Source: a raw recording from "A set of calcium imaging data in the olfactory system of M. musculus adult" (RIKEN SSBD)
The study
Two-photon GCaMP imaging in living adult mice at several stages of the olfactory system, comparing activity during nasal airflow (natural breathing, artificial sniffing or continuous flow) and during odors at several dilutions.

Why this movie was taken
It is one of several repeat trials of field posterior1 at different airflow rates; this is rate 300 (probably mL/min), trial 2. It shows the olfactory bulb, where olfactory sensory neuron axon terminals in glomeruli carry GCaMP (variant not recorded; brighter when calcium rises). Both panels show the same 509 x 509 µm field, 1.99 µm per pixel. Left: fluorescence in gray. Right: dF/F against the mean of 0-9 s, blurred by 4 µm: black no change, red +12%, yellow +32%, white +60% or more, blue -10%, cyan -20%. There are 104 frames, 0.429 s apart (3-frame running mean), 0.0 to 44.2 s of a 45 s recording. Stimulus times are not recorded; onset near 13 s is inferred from other sampled trials, and the end is unknown. There is no breathing trace and no motion or bleaching correction. Single sniffs cannot be resolved; fast flicker or banding may be aliasing.

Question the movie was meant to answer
Does calcium in these terminals change around the time of nasal airflow, and if so where, when and in which direction?

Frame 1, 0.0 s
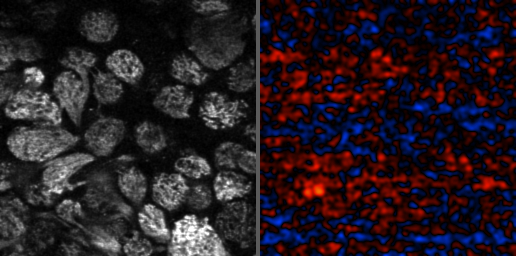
Olfactory sensory neurons in the nose send their axons to the olfactory bulb, where axons expressing the same odorant receptor generally converge on the same glomeruli. There they release glutamate onto mitral, tufted and periglomerular cells. Here GCaMP-filled terminals pack about thirty glomeruli, most roughly 50-100 µm across, with a mottled texture of bright axon tangles threaded around dark gaps, probably unlabelled dendrites and other processes. Some glomeruli taper into streaked strands, probably axon bundles arriving from the nerve layer; the dark surroundings probably hold unlabelled juxtaglomerular cells and vessels.

Spikes open presynaptic calcium channels, so brighter GCaMP reports more terminal calcium. Many sensory neurons are known to respond to air pressure as well as odor, and airflow also carries odorants to the epithelium. The trial asks whether flow alone raises or lowers calcium, and in which glomeruli.

The terminals now appear to be at baseline, before the inferred onset. Resting brightness differs between glomeruli, which may reflect expression, axon density or depth as much as activity. The weak dF/F bands cross glomeruli and dark gaps alike, so they are not glomerular responses and may be aliased breathing movement or scan noise. One small patch, in the frayed end of the curved glomerulus, is about 14% up, perhaps from brief activity or tissue shift.

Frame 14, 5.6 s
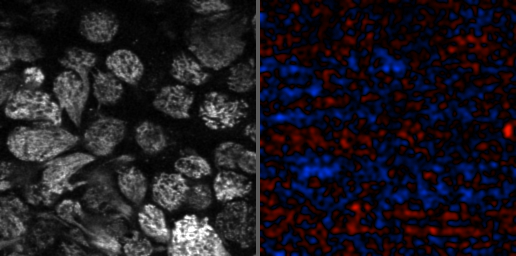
The sensory terminals stay near resting calcium, with no glomerulus showing a sustained rise or fall. This gives the pre-airflow reference, assuming onset is near 13 s. Sensory neurons are known to fire spontaneously, so rest probably means low, unsynchronised calcium entry rather than silence.

The raised patch in the frayed end of the curved glomerulus is gone by 0.9 s. The rest of that glomerulus goes from about 4% above its mean to about 5% below it by 5.6 s. Across the field, the weak excess at the start also gives way to a slight deficit, so bleaching or small tissue movement could contribute as much as falling calcium. A faint rise at the border of two small glomeruli lasts only from about 3.9 to 4.7 s, and a glomerulus at the field margin has a small high spot at 5.6 s. Either could be spontaneous terminal activity, but both are close to the banding in size. The glomeruli keep their shape and position, so any shift is small.

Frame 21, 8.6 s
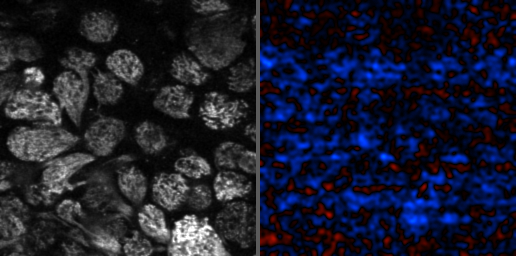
The sensory terminals still hold near resting calcium, and no glomerulus starts a response. This fits a field still waiting for airflow, with only low, unsynchronised spontaneous input.

Much of the field goes from a weak excess around 6.9 s to a weak deficit by 8.2-8.6 s. Dark gaps share it and it still lies in bands, so a slight focus shift, perhaps from breathing, or scan noise explains it better than terminals falling silent together. Because the field was brighter again at 6.9 s, steady bleaching alone cannot explain the changes.

The most localised dip covers the bright oval glomerulus beside the brightest one, reaching about -10% from 8.2 to 8.6 s. Lower spontaneous calcium entry is possible there, but the dip extends toward its neighbour within a band. A meshed glomerulus nearby dips at 6.4-6.9 s and recovers, the curved glomerulus returns near its mean, and the field-margin high spot is gone by 6.4 s. None of these changes lasts.

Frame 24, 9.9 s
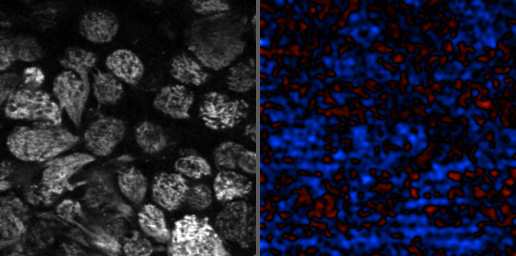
The sensory terminals stay near resting calcium, and no glomerulus begins a sustained rise or fall before the inferred airflow onset. The deficit in the oval glomerulus beside the brightest one, about -7% on average from 8.2 to 9.0 s, roughly halves by 9.4 s. By 9.9 s it is still 4-5% low, but within stripes that run across its neighbours and the gaps between them. This partial recovery and the shared stripes weaken the case for a separate drop in calcium entry there and favour slight tissue movement or scan noise.

A row of three glomeruli, from the large tapered one to a small round one, sits slightly below its mean through 9.4-9.9 s. Reduced spontaneous firing is possible, but the deficit again follows a band. A spot inside the bright, open-meshed glomerulus farther across the field rises slightly at 9.4-9.9 s. It covers only a fraction of the glomerulus, whereas airflow driving many convergent axons together would probably raise calcium across much of it.

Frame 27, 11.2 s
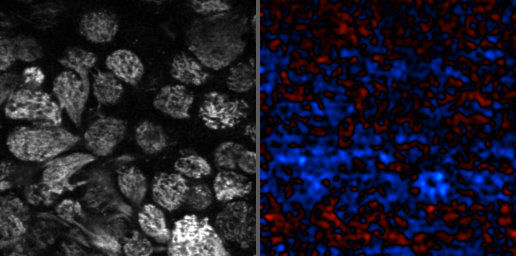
The sensory terminals show no coordinated calcium rise as the inferred airflow onset approaches, but one glomerulus now dips in a way that follows its outline. A round, coarse-meshed glomerulus, beside the small dim one, falls gradually from 10.3 s and by 11.2 s is at or slightly below -10% in a ring around a spared centre. Fewer spontaneous spikes across its convergent axons could lower calcium entry like this, and slow GCaMP decay would make the fall gradual. However, a weaker deficit crosses the curved glomerulus and nearby gaps at the same level, so slight focus movement remains possible. Recovery or persistence should help separate them.

The small round glomerulus in the row noted earlier returns toward its mean, so its deficit was transient. A small glomerulus at the head of the streaked axon strands stays slightly raised, strongest near 10.7 s, perhaps from spontaneous firing. By 11.2 s the rise merges into a wider band, so it is not a clear response.

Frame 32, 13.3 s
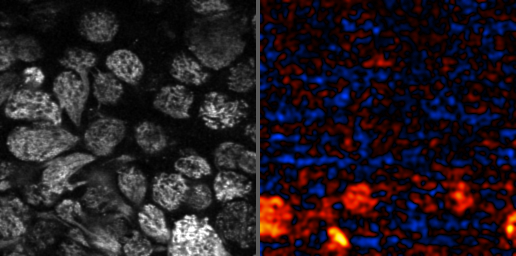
Calcium now rises abruptly in a subset of sensory terminals, the first response that follows glomerular outlines, and its timing fits the inferred airflow onset. None of these sites is clearly raised at 12.9 s. By 13.3 s, one glomerulus at the field margin is up about 10-20%, a patch beside the axon strands exceeds 30%, and the dim glomerulus behind the curved one, the small dim one beside the coarse-meshed one, and an opposite margin site are up about 10-15%. Airflow probably makes their convergent axons fire together, through pressure sensing or carried odorants, opening presynaptic calcium channels.

The brightest and coarse-meshed neighbours barely change, suggesting receptor-specific drive, though low resting signal enlarges dF/F in dim glomeruli. All strong responders lie in the last-scanned rows if scanning runs downward, so the rest may simply not have been sampled yet; the next frames should tell.

The coarse-meshed glomerulus's dip fades by 12.9 s, so it was transient.

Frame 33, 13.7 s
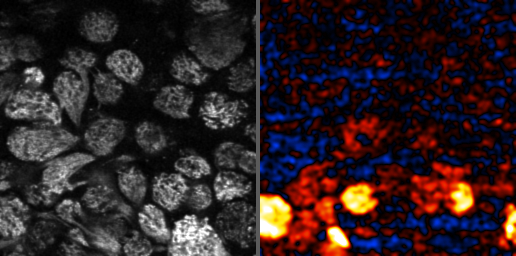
Calcium climbs steeply in the terminals that responded first, and a weaker group now joins them. The margin glomerulus and the patch beside the axon strands average about 40-45% and reach about 60% in places. The glomerulus behind the curved one triples its rise to about 33%, and the small dim one is up about 40%. Sustained firing across their convergent axons probably lets calcium enter faster than it is cleared, although the running mean stretches any sharp onset.

The glomerulus at the head of the strands rises about 12%, the coarse-meshed one about 8%, and the curved one and the middle glomerulus of the row only about 5%, the last around a spared centre. Perhaps fewer of their axons are recruited, or their receptors are less sensitive to the airflow.

The brightest glomerulus, its oval neighbour and most of those farther up the field stay near baseline. A further scan has now passed, so scan order alone no longer explains the earlier pattern, and selective input becomes more likely; slower responses remain possible.

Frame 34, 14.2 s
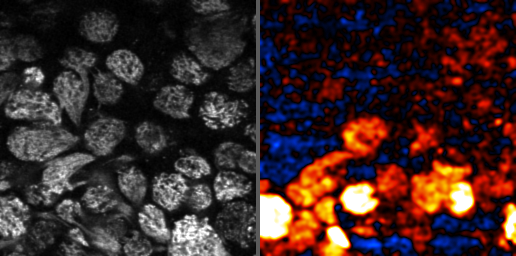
Calcium keeps rising in the sensory terminals, and the second group now responds across most of each glomerulus. The coarse-meshed glomerulus nearly triples to about 23%, the curved one reaches 10-20% and the one at the head of the strands about 22%, while the middle glomerulus of the row reaches about 15%, still around a spared centre that may hold few labelled axons. The small round glomerulus beside it and the tapered one next to the strong responder behind the curved glomerulus reach about 6-11%. The first responders now reach or exceed 60% across much of their area, where the scale stops.

Dark gaps between these glomeruli stay near or below baseline, which favours terminal calcium entry over a focus shift. The large tapered glomerulus and the brightest one barely change, supporting receptor-specific drive by airflow or its odorants, but the brightest one's oval neighbour and the large dim striated glomerulus begin to rise, by about 5%. Scan order cannot explain why some rows hold both responders and unchanged glomeruli.

The weaker group need not have started later: a small rise at 13.3 s could have been lost in noise, and the running mean turns even a step into a three-frame ramp.

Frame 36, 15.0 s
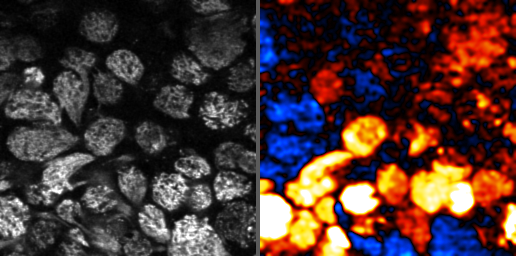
The sensory terminals now split in two directions: calcium keeps climbing in the responders while it falls in a few neighbours. The coarse-meshed glomerulus and the frayed end of the curved one pass 45%. The middle-row one reaches about 30% and its spared centre fills in, so its axons there respond too, only less. Weaker rises of about 8-13% are clear in the oval neighbour of the brightest glomerulus, in the broad end of a teardrop-shaped one and in the large dim striated one. Airflow thus probably recruits many receptor types to different degrees.

The falls are smaller and later. A glomerulus at the field margin, a small one beside the brightest, and the bright streaked end of the axon strands drop to about -8 or -9%; the large tapered glomerulus, the adjoining one and the brightest one reach about -5 to -7%. These dips follow glomerular outlines, with gaps nearer baseline, which argues against banding alone. Lower spontaneous firing in their axons, or presynaptic inhibition by GABA or dopamine from juxtaglomerular cells, could reduce calcium entry. Small focus shifts or bleaching could contribute, so persistence matters.

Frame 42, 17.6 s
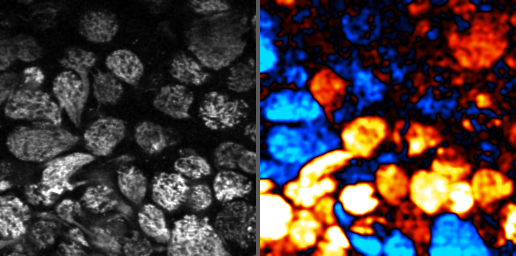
The sensory terminals settle into two opposed, sustained states: most responders level off while calcium keeps falling in the declining group. The large tapered glomerulus, its adjoining neighbour and the brightest one sink to about -13 to -16%, and the one at the field margin and a small one beside the brightest to about -18%. The bright streaked end of the axon strands falls as far; if these are incoming axons, less firing in the nose is a simple cause there, although dopamine receptors that inhibit release are also found in the nerve layer (PMC7304284). The teardrop-shaped glomerulus rises, then holds near 13%, directly against the falling neighbour. This sharp change of sign argues against uniform bleaching or a simple focus shift.

If the fall is genuine, these axons had appreciable resting calcium entry, more than the "low" entry I assumed at 5.6 s. Airflow could suppress their firing in the nose. Active neighbours could also recruit presynaptic inhibition, but other work finds GABA-B inhibition of these terminals largely confined within a glomerulus (PMC7335155); this movie cannot separate them.

Most responders stay high, consistent with continuing input. The small dim glomerulus loses about a fifth of its peak rise and the one at the head of the strands slips from about 25% to 17%, probably through adaptation, while the bright one at the far end of the coarse-meshed cluster climbs to about 28%, so responses differ in time course.

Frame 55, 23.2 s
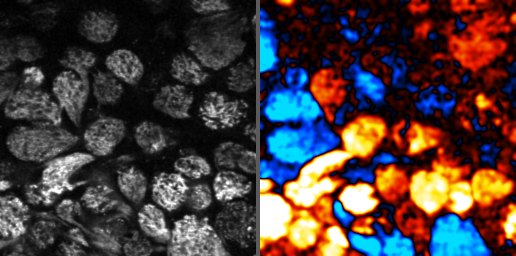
The sensory terminals hold both states for more than five seconds, with little further recruitment, but the responders adapt to different degrees. The curved and coarse-meshed glomeruli stay high, and the teardrop-shaped and large dim striated ones remain about 12-14% up, so calcium entry there probably balances clearance under continuing airflow drive. The strongest sites exceed the dF/F scale, yet their fluorescence shows a slow decline: the small dim glomerulus has lost about 40% of its peak rise, and the margin one and the one behind the curved glomerulus nearly 20%. The glomerulus at the head of the strands fades most, to about 9%. Fading receptor current or feedback presynaptic inhibition within each glomerulus could do this.

The declining group deepens slowly and then levels. The large tapered glomerulus and the brightest one approach or reach -20%, where the scale stops, mostly by about 21 s; the margin one passes it by about 19 s and then holds. A dim glomerulus beside the teardrop dips by about 12% and a meshed one farther across the field by about 7%; the meshed one is lowest near 21 s and partly recovers by 23.2 s. The round glomerulus at the far margin, slightly low at 17.6 s, returns near its mean, which argues against uniform bleaching. Sustained loss of spontaneous firing or tonic presynaptic inhibition would both fit the persistent falls.

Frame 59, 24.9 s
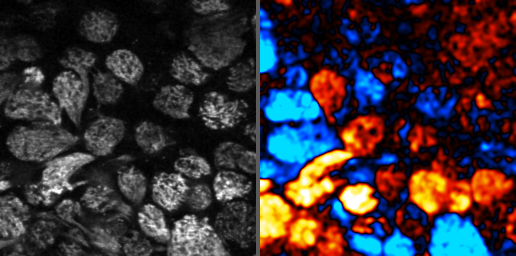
The sensory terminals that airflow had raised now lose calcium together, the first coordinated decline since onset, which probably means the drive has ended or dropped near 23.5 s. The fall starts weakly at 23.6 s and is clear by 24.0 s. By 24.9 s the middle-row glomerulus has fallen from about 33% to 12%, its small round neighbour and the large dim striated one to about 6-7%, the coarse-meshed and small dim ones to about 25-28%, and the curved one to about 40%. With fewer spikes, presynaptic channels admit less calcium while pumps and buffers clear it; GCaMP unbinding and the running mean stretch the decline. Sudden adaptation is less likely across so many glomeruli after a long plateau.

The rates differ. The patch beside the strands, among the first to respond, collapses from near 60% to under 20%, whereas the glomerulus behind the curved one loses only about a third of its rise and still looks bright partly because it had exceeded the scale. The glomerulus at the head of the strands, already adapting, drops about 5% below its resting level, as if its axons fall briefly silent after the drive. The teardrop-shaped glomerulus holds about 12%, so a uniform dimming does not fit. The suppressed group does not rebound; its suppression may therefore outlast the drive, through slow recovery of firing or lingering presynaptic inhibition, though slow bleaching could contribute.

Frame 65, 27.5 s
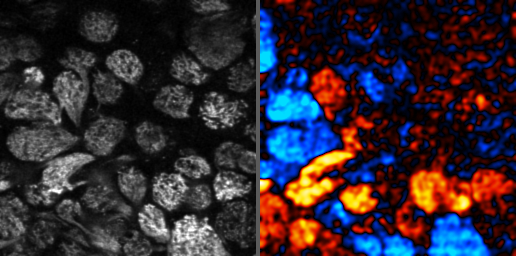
The sensory terminals return toward rest from both directions, as expected after the airflow drive falls. The middle-row glomerulus, its small round neighbour, the large dim striated one and the patch beside the axon strands are near baseline by 27.5 s, while the margin responder drops to about 11% and the glomerulus behind the curved one to about 25%. The coarse-meshed and curved glomeruli barely fall after about 25.7 s, staying near 20% and 30-40%, and the teardrop-shaped one holds near 11%. Such a tail probably outlasts GCaMP unbinding alone, so their axons may still fire, perhaps driven by odorant left in the mucus or by natural breathing. The glomerulus at the head of the strands does the reverse, staying 7-9% below rest, which fits reduced firing after it had been driven.

From about 25.7 s some of the suppressed group begin to recover: the brightest and large tapered glomeruli lift to about -12 to -14%, and the meshed one farther across regains its mean, which weakens bleaching as the main cause. The neighbour of the large tapered one stays near -20%. Returning spontaneous firing or fading presynaptic inhibition would fit. The brightest one's oval neighbour rises slightly around its rim, which could equally reflect a small tissue shift.

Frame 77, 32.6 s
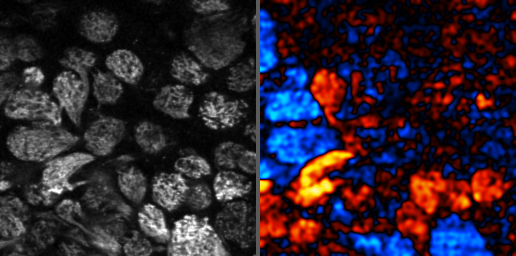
The sensory terminals keep returning toward rest, but at very different rates, so airflow leaves lasting activity in some glomeruli after the main drive falls. The glomerulus behind the curved one drops fastest, from about 25% to 15% by 29.2 s, then to a patchy 8%. The coarse-meshed glomerulus slides to about 14%. The curved one stays near 30-40% toward its frayed end, and the teardrop-shaped one holds near 11%.

One sensor in similar axons should not decay at such different rates, so continued firing or slower calcium clearance in the persistent terminals is likelier. Odorant lingering in the mucus or natural breathing could sustain it; a small tissue shift may add an offset.

The suppressed glomeruli recover slowly and incompletely. The neighbour of the large tapered one lifts from almost -20% to about -14%, and the brightest one eases toward -10%, as if spontaneous firing were returning or presynaptic inhibition fading. Bleaching may hold back full recovery. The brightest one's oval neighbour is now about 10% up beyond its rim, so a rim shift alone explains it less well.

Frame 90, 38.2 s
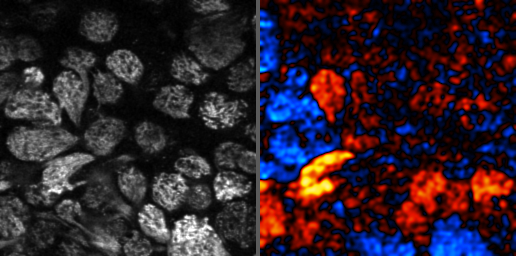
The sensory terminals now change only slowly, and the after-effects of airflow concentrate in a few of them. The curved glomerulus holds about 30-40% toward its frayed end, the bright one at the far end of the coarse-meshed cluster holds near 16%, and the teardrop-shaped one stays near 11%. Passive clearance should keep lowering calcium, so this flat tail makes slower clearance, which I allowed at 32.6 s, less likely in these. Continued firing, driven by lingering odorant or natural breathing, fits better, and the margin responder even climbs back from about 8% to 14%. The coarse-meshed glomerulus and the small dim one beside it still drain, to about 12% and 8%, and the one behind the curved glomerulus fades into scattered spots.

The large tapered glomerulus keeps recovering, to about -6%, with parts near its mean, and its neighbour lifts to about -10%. Returning spontaneous firing or fading presynaptic inhibition could explain this. Because the adjacent curved glomerulus barely changes meanwhile, one shared focus shift is a poor explanation. The brightest glomerulus stays near -8 to -10%, so lasting suppression, bleaching or a fixed tissue offset remains possible there.

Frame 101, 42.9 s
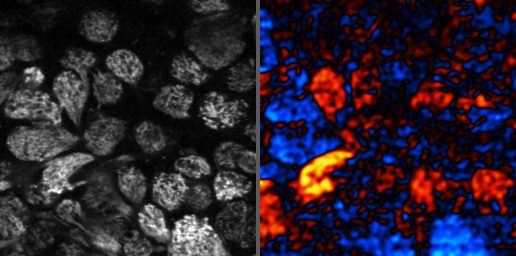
The after-effects of airflow now separate further: calcium stays up in some sensory terminals and drains from others. The curved glomerulus still holds about 30% toward its frayed end and the teardrop-shaped one about 10%, which still suggests continued firing. The coarse-meshed glomerulus, however, thins to patches near 10%, the small dim one beside it reaches baseline, and the bright one at the far end of their cluster slips from about 16% to 10%. Fading drive or slow clearance could both fit this cluster. The margin responder's late climb also subsides, to about 9%.

The brightest glomerulus's oval neighbour stays raised until about 40.3 s, then falls nearly to baseline. Late weak activity may be ending there, but the brightest one deepens slightly at the same time, so a local focus shift is possible. The large tapered glomerulus and its neighbour reach about -6% by 40.3 s and stop recovering, consistent with residual suppression or bleaching. In the bright, open-meshed glomerulus farther across, one edge rises while the opposite side dips, probably through slight sideways tissue movement.

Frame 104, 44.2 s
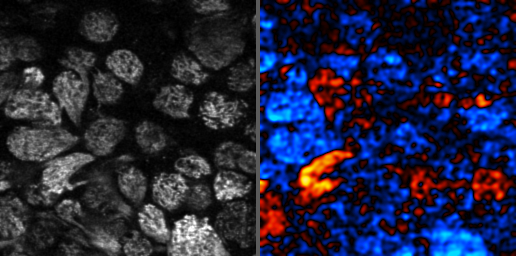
The sensory terminals end the recording with their opposed after-effects still in place, beneath a small downward drift shared by much of the field. From 43.3 to 44.2 s the curved glomerulus slips to about 20-30% toward its frayed end and the teardrop-shaped one breaks into patches averaging about 6%. Meanwhile the large tapered glomerulus and its neighbour deepen to about -10%, and several previously near-baseline glomeruli dip too. Terminals with such different histories, and some gaps between them, move together, so a slight focus shift, as suspected at 8.2-8.6 s, is likelier than a shared drop in calcium entry. Real fading in the teardrop cannot be excluded.

Across the trial, calcium rises in many glomeruli from about 13.3 s, falls more slowly in a few, and starts reversing in most responders near 23.5 s. This fits selective airflow drive with suppression in some inputs, although the recording stops before every glomerulus returns to rest, and without a breathing trace the cause of the lingering activity stays open.

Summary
Olfactory sensory neurons carry signals from the nose to glomeruli in the olfactory bulb, where spikes let calcium into their terminals and trigger glutamate release. Axons sharing a receptor generally converge, so each glomerulus largely reports one input type. Until about 12.9 s the terminals stayed near resting calcium, with only brief, mostly banded fluctuations. At 13.3 s calcium rose abruptly in several glomeruli, and by 15.0 s many were up 20% to over 60%, probably because airflow or the odorants it carried made their axons fire. A smaller group, including the large tapered glomerulus, its neighbour, the brightest one and one at the field margin, sank to about -20% or beyond by 19-23 s, as if spontaneous firing or calcium entry were suppressed. Both states held until about 23.5 s, although some responders adapted, one by about 40%. Most responders then fell, probably as the drive ended. Recovery was uneven: by 44.2 s most responders were near rest, the curved glomerulus was still up 20-30% toward its frayed end, and several suppressed ones remained about 10% below baseline.

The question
Yes, terminal calcium changes, in both directions. Increases begin at 13.3 s, follow glomerular outlines and spread to a second group by 15.0 s, while many glomeruli farther up the field barely change. Decreases emerge by about 15 s and deepen to 21-23 s; at 17.6 s the rising teardrop-shaped glomerulus directly borders a falling one. Most increases reverse from 23.6-24.9 s. Three other trials at this rate repeat the same map of rises and falls with the same onset and reversal times, so place, time and direction are clear for the larger responses. In a trial at rate 50 the main responders start just as promptly but most have fallen to about 10% or less by 17.6 s, so the sustained plateau seems to depend on flow. The link to airflow is still inferred, because stimulus times and breathing were not recorded, and flow cannot be separated from carried odorants. Small late dips could reflect bleaching or focus drift.

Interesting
1. The curved glomerulus stays raised for some 20 s after most neighbours begin falling, and does so in the other trials at this rate too, so a chance tissue shift is unlikely. Its axons may keep firing to retained odorant or natural breathing. I am sure of the persistence, unsure of the cause. Odor-filtered air and a breathing record would test this.

2. Suppression takes about 2-3 s from onset to reach half its depth, against about 0.5-1.5 s for excitation, and recovers to half only by about 28-35 s, when most responders have already fallen. The slow start need not mean slow inhibition: responders lose half their rise in about 1-3 s once the drive drops, so axons that simply stop firing would fade as slowly. Reduced firing in the nose, or GABA or dopamine acting on terminals, could cause it, but GABA-B inhibition of these terminals is reported to be largely within a glomerulus (PMC7335155), which makes spread from active neighbours less likely. I am fairly confident the suppression is real. Blocking GABA-B and D2 receptors in the bulb, with a calcium-insensitive reference dye to correct drift, should separate these.

3. Several of the strongest responders are dim at rest, and one behind the curved glomerulus becomes distinct only when active, whereas some bright glomeruli are suppressed. Low versus high resting firing could explain this, and in awake mice resting glomerular calcium does differ between glomeruli and falls when a nostril is plugged (PMC13116878). Expression, depth and dF/F scaling still confound it, so my confidence is low. Silencing the nerve and measuring the remaining fluorescence would test it.

